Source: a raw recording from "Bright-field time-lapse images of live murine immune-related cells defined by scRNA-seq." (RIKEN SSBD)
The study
The depositors filmed single live mouse cells in bright field, then isolated each with an automated cell picker and profiled it by single-cell RNA sequencing, which gave its type. One set covers three cell lines (T cell, leukemia, hematopoietic progenitor); the other covers primary CD4+ T, CD8+ T and B cells from blood.

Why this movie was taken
It is one of many recordings pairing a cell's appearance over time with its sequencing-defined type, and was not chosen for any event. This cell was assigned to the leukemia line; the three lines were apparently imaged as a mixture (inferred from the file name). No treatment, stimulus or control is recorded; medium, temperature and substrate are unknown. Nikon Ti2-E, 20x objective, transmitted light, one focal plane, no fluorescent marker; grey levels are optical contrast and depend on focus. 30 frames, 1 min apart, 0 to 29 min. The field is a 32 x 32 µm crop, enlarged 4x to 400 x 400 pixels (0.08 µm per pixel), with fixed contrast. The crop appears to be re-centred on the cell in each frame (inferred), so travel across the dish cannot be measured.

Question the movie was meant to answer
What do the outline, surface and internal texture of this cell look like over 29 min, and do they change?

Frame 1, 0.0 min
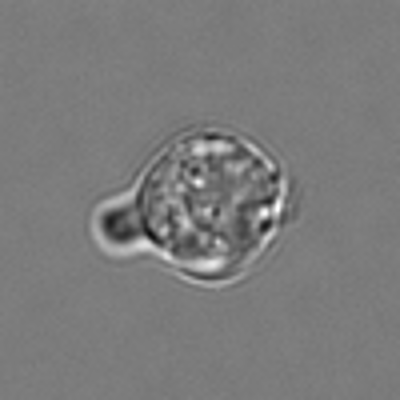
This is a single mouse leukemia-line cell, a blood-lineage cell that in culture usually grows loosely attached or in suspension. A thin actin-myosin cortex under the plasma membrane keeps such cells round by balancing tension against internal pressure. Where the cortex weakens or detaches, cytoplasm can push the membrane out as a bleb, which is normally pulled back once actin reassembles beneath it. The nucleus typically fills much of these cells, leaving mitochondria, vesicles and lipid droplets in the remaining cytoplasm. No stimulus is recorded, so the recording tests what the outline, surface and interior do unprompted before the cell is picked for sequencing.

At the start the cell is already polarised: a nearly round body about 12 µm across carries one blunt lobe, roughly 4 µm long, joined by a broad base. The lobe is smooth while the body is packed with granules, so it probably holds organelle-poor cytoplasm, though a lobe raised to another focus would also hide granules. A bleb, a uropod (the knob-like rear of a migrating leukocyte) or an early sign of injury would fit; its behaviour over time should help separate these. Opposite the lobe the rim is broken by refractile spots, with a faint wisp just outside it, which could be granules at the edge or a small patch of ruffled membrane. Elsewhere the margin is continuous, as expected of an intact membrane, and no nuclear boundary can be made out with confidence.

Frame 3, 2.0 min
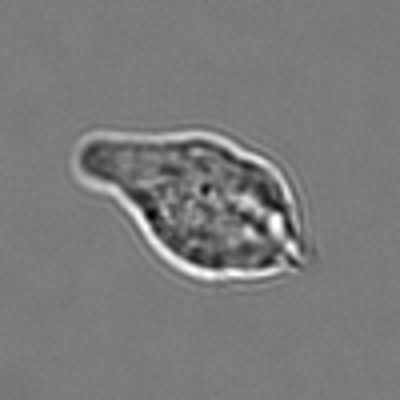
The cell is migrating with its lobe behind. Measured against the background, it travels about 12 µm in the first minute and 14 µm in the second, away from the lobe and toward the opposite end, which by 1 min has drawn out into a thin point. As it goes it stretches from about 15 to nearly 19 µm, and by 2 min the lobe has merged into a broad, tapering rear without a neck. The whole cell, lobe included, is displaced, so this is travel and not just a change of outline.

The pointed end is therefore the front, not a tail held back by an attachment. The bright and dark streaks converging on its tip at 2 min are probably folded or ribbed membrane, as actin-driven ruffles would give seen edge-on, though refractile granules there could look similar. A granule-poor cap along one flank at 1 min may be another thin part of the front. The lobe, trailing and organelle-poor, fits a uropod better than a bleb-like front, with myosin contraction probably squeezing that end. The coordinated change and intact margin argue against injury.

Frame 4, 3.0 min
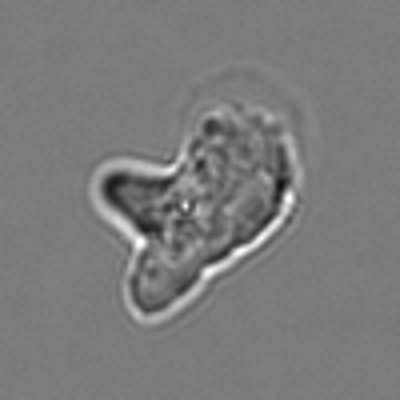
The cell slows sharply and broadens its front. It travels only about 3.5 µm in this minute, after 14 µm in the last, and still moves away from the lobe, so the rear is kept even though the elongated shape is lost. The pointed tip has been drawn in, and the cell now pushes out on both flanks of its former axis: a new blunt lobe on one side and a broad granular end on the other.

The old lobe stands out again, 5-7 µm long, dark-cored and granule-poor, and it has moved forward only about 4-5 µm with the body. A sharp cleft separates it from the new lobe, which holds a few granules and could be cytoplasm entering where the cortex yields or an actin-driven pseudopod. The granular end has lost its crisp rim, and a faint, sharply bounded arc runs about 3 µm beyond it. This is probably a thin membrane veil spreading from a new front, although an optical fringe from an end out of focus would look similar. No granules lie outside it, so rupture is unlikely.

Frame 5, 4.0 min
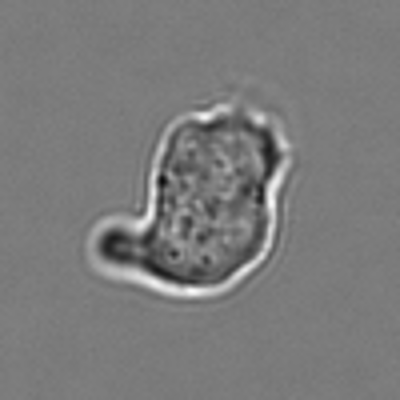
The cell pulls in its second lobe and keeps the old one as its rear. Within a minute the two-lobed form has given way to a compact body, about 14 by 9 µm, with one narrow lobe about 4 µm long. Measured against the background, this lobe has moved only about 3 µm from the old lobe's place and lies about 10 µm from the tip of the newer one, so the newer lobe was taken back into the body and the original survived. Granules now fill the body almost to the lobe's base, as expected if they followed the clear cytoplasm in. A lobe that outlasts its neighbour fits a maintained rear better than a bleb, which in other cells is usually pulled back within about 2 min [PMC4632591].

The body has moved about 5 µm toward the end that carried the arc. That end has regained a sharp but scalloped margin, and the arc has shrunk to a faint wisp, so the veil has probably been largely withdrawn and its membrane gathered into puckers by contracting cortex. The restored margin makes lasting rupture there less likely, though a change of focus could also sharpen it.

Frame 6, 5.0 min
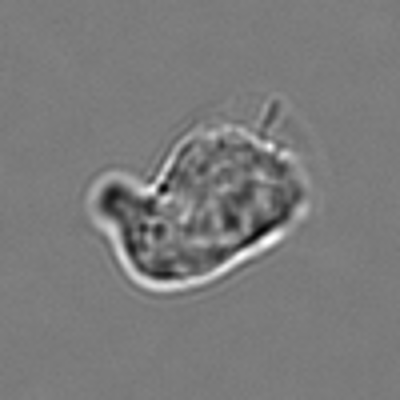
The cell sets off again, moving about 12 µm in this minute toward its tapering end, with the lobe trailing. It has stretched out from its compact form to a body about 16 by 10 µm. The lobe is still about 4 µm long and largely free of granules, with a wider base, and has been carried along with the body, so it persists as one structure instead of being left behind or resorbed. Ringed granules sit just in front of it; vesicles gather near the rear in other migrating leukocytes, but whether these are vesicles cannot be told here.

From the shoulder of the leading end the cell extends a straight spike about 3 µm long, which reaches the edge of a faint outer arc. Because this end leads, the spike is unlikely to be a retraction fibre. It is probably a rib or filopodium within a thin membrane veil, since linear ruffles in other cells combine columnar spikes with veils [PMC11507850]. Its presence makes a real veil more likely than a purely optical fringe, though the softer margin and blurred interior suggest this end has shifted in focus.

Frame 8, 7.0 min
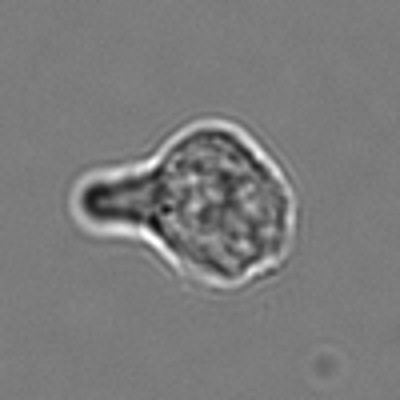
The cell keeps running away from its clear lobe, covering about 6 µm by 6 min and a further 13 µm by 7 min, so the ruffling end is the front and the lobe the rear. At 6 min the front bears several short projections within the faint arc, which fits a thin, ribbed, ruffling veil. By 7 min the cell has withdrawn most of it and rounded up, with only a faintly puckered stretch on one flank, although it moved far in that minute. The veil was therefore either spent in the run or drawn in at its end, too quickly to see at one frame a minute.

The lobe holds about 4 µm long through 6 min, then lengthens to nearly 6 µm, probably drawn out as the body moves ahead of it. Granules stop at its neck; a dense actin network or a constricted neck could exclude them. A knob trailing behind a ruffling front is the usual polarity of a migrating leukocyte, and its persistence makes a bleb unlikely. Uropods of T cells, however, hold mitochondria and endo-lysosomes [PMC13503823], so a clear knob is not a typical one.

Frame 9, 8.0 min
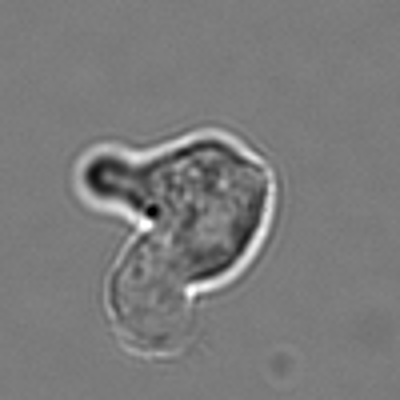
The cell has opened a second, much larger outlet: within a minute it pushes a broad protrusion, about 7 µm wide and 7-8 µm long, out of the flank beside the old lobe. At 7 min the rim was interrupted on this flank, perhaps where the cortex was already yielding. Sharp notches on both sides of the neck suggest stiff or contracting cortex bounding the opening. Granules extend well into the new protrusion, so body cytoplasm is flowing in, unlike in the old lobe. Its thin, faint margin suggests a low, flattened extension, perhaps an actin-driven pseudopod spreading on the dish; a large bleb, or a part lying at another focus, could look similar.

The old lobe survives, shortened to roughly 4-5 µm with a rounder tip, and a dense granule stays at its base. This strengthens the case for a maintained, knob-like structure, while the new protrusion is the better candidate front. The flank pucker is no longer seen.

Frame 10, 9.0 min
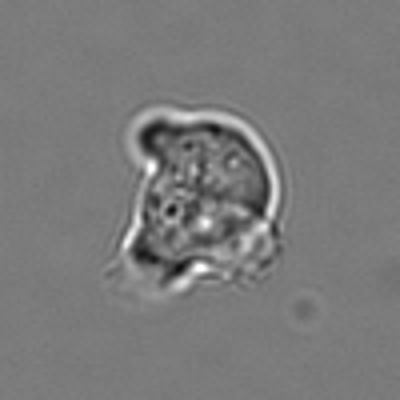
The cell pours its body into the broad protrusion opened at 8 min, so that protrusion is now the working front. The neck has opened from about 6.5 to 10 µm, leaving one body about 12 by 15 µm. The dense granule, if it is the same one, has left the base of the old lobe and now lies about 4 µm beyond the adjoining notch, on the protrusion side. Measured against the background, the far side of the body and the granule each advance about 4 µm while the notch and the front's distal edge shift less than 2 µm. Flow into a held protrusion gives this pattern; withdrawal of the protrusion would have brought its edge back instead.

The front has lost its smooth, rounded outline. It now carries a small spike, a faint veil and a puckered, ribbed patch, suggesting actin ruffling or gathered membrane; focus also contributes. The old lobe shrinks to a roughly 2 µm stub at the opposite end, as a trailing knob being absorbed would. Contraction of the rear cortex probably helps drive the flow, though no motor is labelled.

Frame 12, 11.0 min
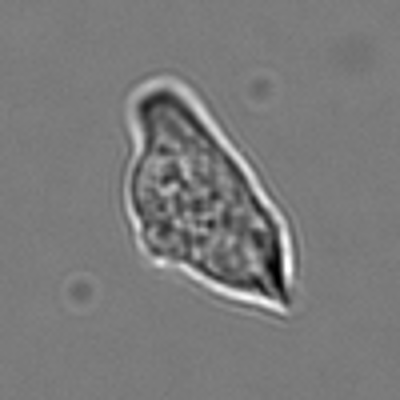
The cell is again organised along one axis and migrating, with the ruffling end as its front. By 10 min the body has gathered into a compact form about 13 by 11 µm, with a crumpled patch and faint veil reaching about 4 µm beyond it, as actin-driven membrane folding might produce. By 11 min the cell has stretched to about 20 by 10 µm. The veil gives way to a sharp tip with dark converging streaks, perhaps folded membrane or tensed actin bundles; the leading end had a similar point at 1-2 min.

Measured against the background, the cell travels about 7 µm in the first minute and 12 µm in the second, toward the veil and then the sharp tip. At the opposite end a granule-poor blunt lobe is drawn out again, so my 9 min reading that the old lobe was being absorbed was premature. A rear that almost vanishes and re-forms at the trailing pole supports a uropod-like structure that is renewed as the cell moves. Features at different focal depths recede together and the path follows the cell's own axis, which makes passive drift in moving medium unlikely.

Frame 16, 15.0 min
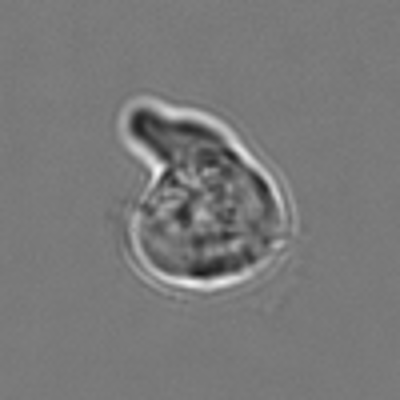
The cell keeps one axis and runs fast behind a front that repeatedly folds and smooths. It travels about 13 µm by 12 min, about 21 µm between 13 and 14 min and 10 µm by 15 min, always away from the knob; the 12-13 min step cannot be measured securely. By 12 min the sharp tip of 11 min has opened into irregular folds reaching about 6 µm out, as actin-driven ruffles would. This favours folded membrane over tensed bundles for the earlier streaks. By 13 min most folds have collapsed to a small patch and the body has rounded.

At 14 min, at the end of the longest step, a refractile ridge or groove about 9-10 µm long runs back from the front across the body. It is probably a deep surface fold, perhaps a ruffle swept rearward. By 15 min it has gone, leaving a broad, smooth end with a small crease and a faint veil.

The granule-poor knob trails throughout, narrowing at 14 min, then bending as its base widens, which supports a maintained uropod-like rear. A round refractile body, nearly 2 µm across, appears near its base only at 13 min. It could be a macropinosome, since ruffles can trap fluid as they close, but no uptake is visible, and a droplet or vesicle passing through focus would look similar.

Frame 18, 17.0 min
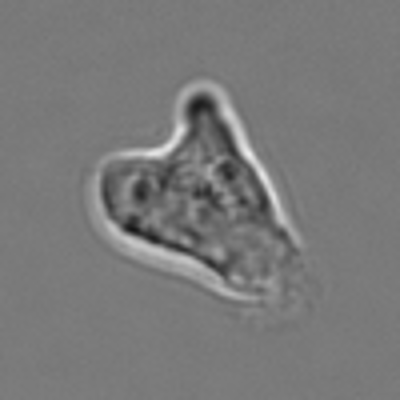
The cell steers while running with its knob behind. It covers about 10-11 µm in each minute, and its heading bends by some 30-35° from one minute to the next, in the same sense both times. Relative to the knob, the ruffling veil lies on one flank at 15 min, on the other at 16 min, and back across by 17 min; the path bends toward the flank that carried the veil at 16 min. Local actin assembly may be alternating between competing sites, although rolling of the cell could also shift the veil.

At 16 min a bright, curved fold about 5-6 µm long runs inward from the veil and ends beside a dense spot. By 17 min the fold is gone, and that flank is a smooth, blunt lobe holding a dark, ringed body 1-2 µm across. The fold may have trapped fluid as a macropinosome, but its closure was not seen and similar dark bodies lie elsewhere.

The other branch now carries the veil, and its finely textured, granule-poor end suggests thin, spreading cytoplasm. The knob's base has drawn out into a cone, probably under tension between rear and advancing body.

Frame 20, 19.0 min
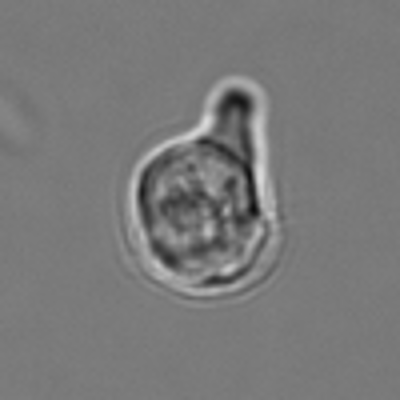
The cell slows almost to a stop as it withdraws both front branches and rounds up, yet it keeps its rear knob, so the rear is outlasting any single front. It travels about 5 µm in the first minute and only 2 µm in the second, after 10-11 µm per minute before. By 18 min the veil has switched flanks again and reaches about 3-4 µm beyond the body, while the opposite flank bulges with a granule-poor crescent about 2 µm thick. That crescent could be cytoplasm pushed out as a bleb or a surface fold. By 19 min both are gone, leaving a body about 10 by 12 µm with a small crease and step on the flank opposite the 18 min veil. Loss of the front with loss of speed suggests that the ruffling end supplies the drive. Contraction of the cortex probably causes the rounding, though loss of adhesion at the front would also allow it.

The knob is now about 4-5 µm long and set off-centre. A dark arc across its base, continuous with the body's rim, marks where granules stop. It may be a band of dense cortex that excludes organelles, or the rounded body's edge overlapping the knob at another height.

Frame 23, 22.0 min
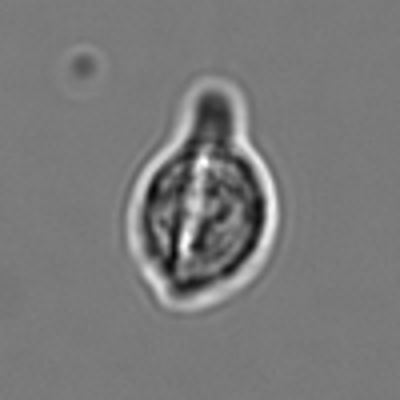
The cell runs another cycle of pause, extension and gathering, with the knob at the trailing end. It moves only about 2 µm by 20 min, when the front has tapered to a faint, ribbed veil, probably actin ruffles. By 21 min it has travelled some 13 µm: the veil has given way to a broad, smooth, granule-poor lobe, the cell is about 19 µm long, and granules fill all but a 2 µm stub of the rear. By 22 min it has gone a further 14 µm, the body has compacted to about 10 by 12 µm and a 4-5 µm knob is drawn out again, so this rear is remodelled rather than rigid.

A bright line about 9 µm long now runs from near the knob toward the front, like the 14 min ridge, and again follows a fast step. It is probably a surface fold, perhaps a ruffle swept back or membrane buckling as the body shortens.

A blurred particle ahead at 20 min lies beside the front at 21 min and level with the knob at 22 min. It shifts with the rest of the background, as a stationary object passed by a migrating cell would, so drift in moving medium is unlikely.

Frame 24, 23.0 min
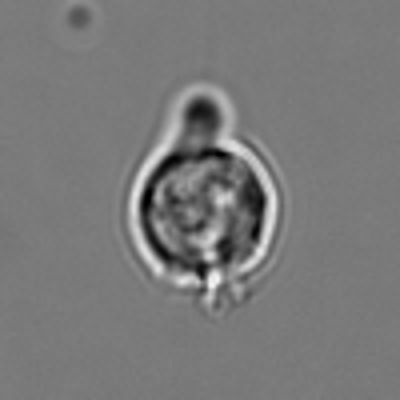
The cell slows and finishes rounding up, confining its membrane activity to a small patch opposite the knob. It travels about 4 µm this minute, after some 14 µm in the last. The body is now nearly circular, about 10-11 µm across, and the long ridge of 22 min has gone. In its place a broken, curved trail of bright spots runs inward from a crumpled patch that reaches about 2-3 µm beyond the body. The cell has probably relaxed the long fold while actin ruffling or gathered surplus membrane puckers the front, although a new fold could look similar. The rim is interrupted only there, and no contents are seen escaping.

A very faint straight streak now trails from the knob, back along the path just travelled. It is probably a retraction fibre, a membrane strand still stuck to the dish behind the rear, and could help hold the cell back; so faint a line could also be a strand of debris.

One flank also carries a smooth, granule-poor crescent, like that at 18 min, perhaps clear cytoplasm under a yielding cortex. The knob persists at 4-5 µm with a rounder tip, and the dark arc across its base has returned, again marking where granules stop.

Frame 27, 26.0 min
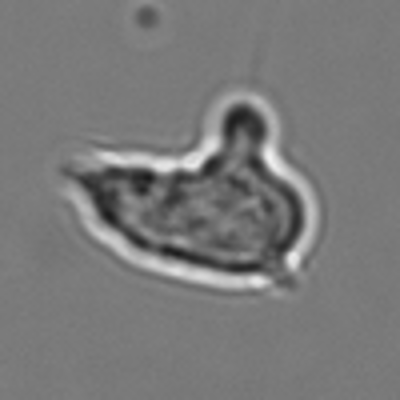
The cell stays nearly in place for two minutes, apparently moored by its rear, then turns its front sharply toward one flank. It moves only about 1.4 µm in each minute to 25 min, while the knob shifts by less than half a micrometre and the faint streak behind it remains at 24, 25 and 26 min. A line that lasts and always meets the knob fits a retraction fibre, which supports a uropod, although attachment to the dish is not shown directly. At 24 min the body is round, with the knob shortened to about 3 µm and a continuous bright line about 7 µm long running along its axis. My 23 min view that the fold was relaxing was therefore premature, or a new one formed. It probably stores surplus membrane. By 25 min only a short remnant is left, as the front tapers to a small tuft of folds.

By 26 min the cell has driven a broad protrusion about 11 µm out from one flank, making it nearly 20 µm long. Granules fill it almost to a pointed, frayed tip, so body cytoplasm has flowed in, probably with actin assembly and cortical contraction. The old front survives as a stub, suggesting it lost the competition. The knob, now on the side, has moved only about 2 µm.

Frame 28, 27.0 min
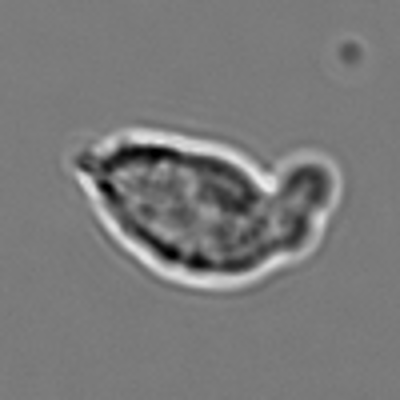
The cell commits to the flank protrusion of 26 min as its front and brings the rest of the body into line behind it. It travels about 16 µm in this minute toward the new tip, and the knob, which had hardly moved before, is pulled about 10 µm after it. The old front's stub is gone, and the knob, which stuck out sideways, now lies at the end opposite the tip, so the cell again has one axis, about 20 µm long. Cytoplasm probably flowed forward while cortical contraction drew in the former flank; a rolling cell could add to the swing.

The rear is now a bent, granule-poor knob with a second bulge beside it, separated by a shallow notch. This bulge is probably the emptied old shoulder gathering into the rear. The front's frayed tip has condensed to a small tuft of folds.

The streak no longer runs from the knob, so if it was a retraction fibre it has probably let go or snapped as the rear moved off. Its former place now lies outside the field, so whether it was left on the dish cannot be seen.

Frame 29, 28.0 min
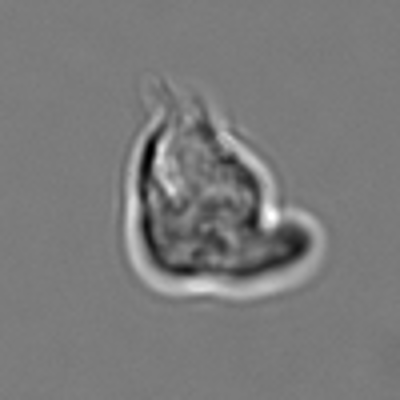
The cell keeps running, about 13 µm in this minute, and bends its path by only about 20°. The pointed front of 27 min has been passed by the body and replaced with a broad, ribbed veil reaching about 3 µm beyond it. The veil lies roughly at right angles to the knob and on the side of its notch, so the front has swung around relative to the rear much more than the cell has changed course. The cell has probably shifted actin assembly to this side while its cortex pulled in the former tip, a change that could be the start of a turn. Bending or rolling of the cell would look similar.

A bright fold about 5 µm long runs inward from the veil, like that at 16 min. It is probably membrane swept back from the ruffle or gathered as the cell shortened.

The second rear bulge has merged away, leaving one smooth, granule-poor knob about 4 µm long, which has moved forward with the body. The rear again outlasts a front, supporting a uropod-like structure.

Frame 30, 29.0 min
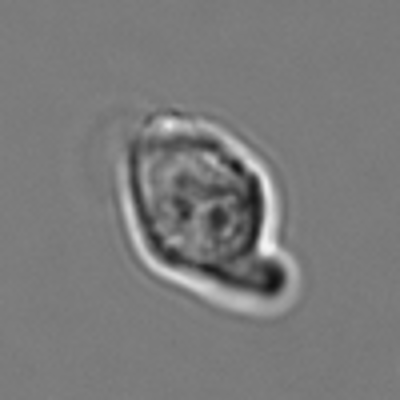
The cell slows and gathers in its ribbed front, coming back to one axis with its latest active patch nearly opposite the knob. It travels only about 4 µm in this minute, after 13 µm in the last. The veil of 28 min has collapsed to a low crumpled rim with a granule-poor strip behind it, and the long fold is gone. Contracting cortex probably drew that membrane in as actin ruffling subsided. A very faint arc lies about 3 µm beyond the front corner on the side toward which the cell is moving, perhaps a thin new veil, though an optical fringe would look similar.

The knob is shorter and narrower, about 3 µm long, but still granule-poor and set off by a sharp notch. Two dark bodies, one ringed and over 1 µm across, now stand out inside; they could be vesicles, macropinosomes or nucleoli.

Over 29 min, then, the cell migrates in runs and pauses, remodelling its front almost every minute while one knob trails at the rear. This is amoeboid migration rather than injury; the knob behaves as a uropod, although its molecular identity remains untested.

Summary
This leukemia-line cell migrates in runs and pauses, with a granule-poor knob trailing and a front that is rebuilt almost every minute. Measured against background features, it covers about 240 µm in 28 measurable minutes, averaging 8-9 µm per minute, and every step longer than 3 µm leads away from the knob. Actin ruffling at the front and myosin contraction behind probably drive this, but neither was labelled. From 0 to 2 min the cell runs toward a pointed front; it then slows, widens into two lobes and a veil, and keeps the older lobe as its rear. It runs again from 4 to 7 min behind a ruffling veil. At 8-9 min granular cytoplasm pours into a broad flank protrusion, and by 11 min the cell is stretched along one axis. It runs fast until 17 min, with one step of about 21 µm (13-14 min) and a steadily bending path (14-17 min), then rounds up and nearly stops. It runs again at 20-22 min, pauses nearly in place at 23-25 min, turns sharply at 26 min, runs to 28 min and slows. The knob shrinks to about 2 µm at 9 and 21 min but re-forms, so this rear is longer-lived than any front, though not rigid.

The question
The movie answers this partly. Outline and surface clearly change: the outline varies from nearly circular (23-24 min) to about 20 µm long (11, 26 and 27 min), while the surface alternates between smooth margins (15 min) and spikes, veils or puckers (5, 16, 23 and 28 min). The interior stays granular, with granules mostly absent from the knob and entering some protrusions (8 and 26 min). Individual bodies cannot be followed reliably, nor a nucleus identified, because rotation and focus alter the texture. No lasting rupture or progressive loss of contents is seen. Three other recordings of this line also show a knob opposite a ruffling end, so the form is not unique to this cell, but so few cells cannot show how typical it is.

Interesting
1. The knob trails throughout, re-forms after shrinking and excludes granules, sometimes behind a dark basal arc (19 and 23 min). I am confident that it is the rear and moderately confident that it is a uropod. Uropods of T cells hold mitochondria and endo-lysosomes [PMC13503823], so the missing granules are odd, unless a raised knob hides them by focus. Labelled actin, myosin, ezrin, CD44 and lysosomes would test this.

2. Long bright lines appear along the body and disappear within a minute or two. Those at 14, 16, 22 and 28 min follow steps of 10 µm or more, whereas the one at 24 min appears in a nearly stationary, round cell. They may be ruffles swept back from the front, or folds storing surplus membrane. My confidence is moderate to low, since they could also be optical ridges. Membrane-dye 3D imaging would show folds, and osmotic swelling should flatten stored ones.

3. A faint streak trails from the knob from 23 to 26 min. The knob moves less than half a micrometre per minute until 25 min and about 2 µm in the next; by 27 min the streak is gone from the knob and the cell has run about 16 µm. A retraction fibre may moor the rear, so that its release frees the cell to run. My confidence is low, from a single episode in which the front also changed. Interference-reflection imaging, or cutting such fibres with a laser, would test it.

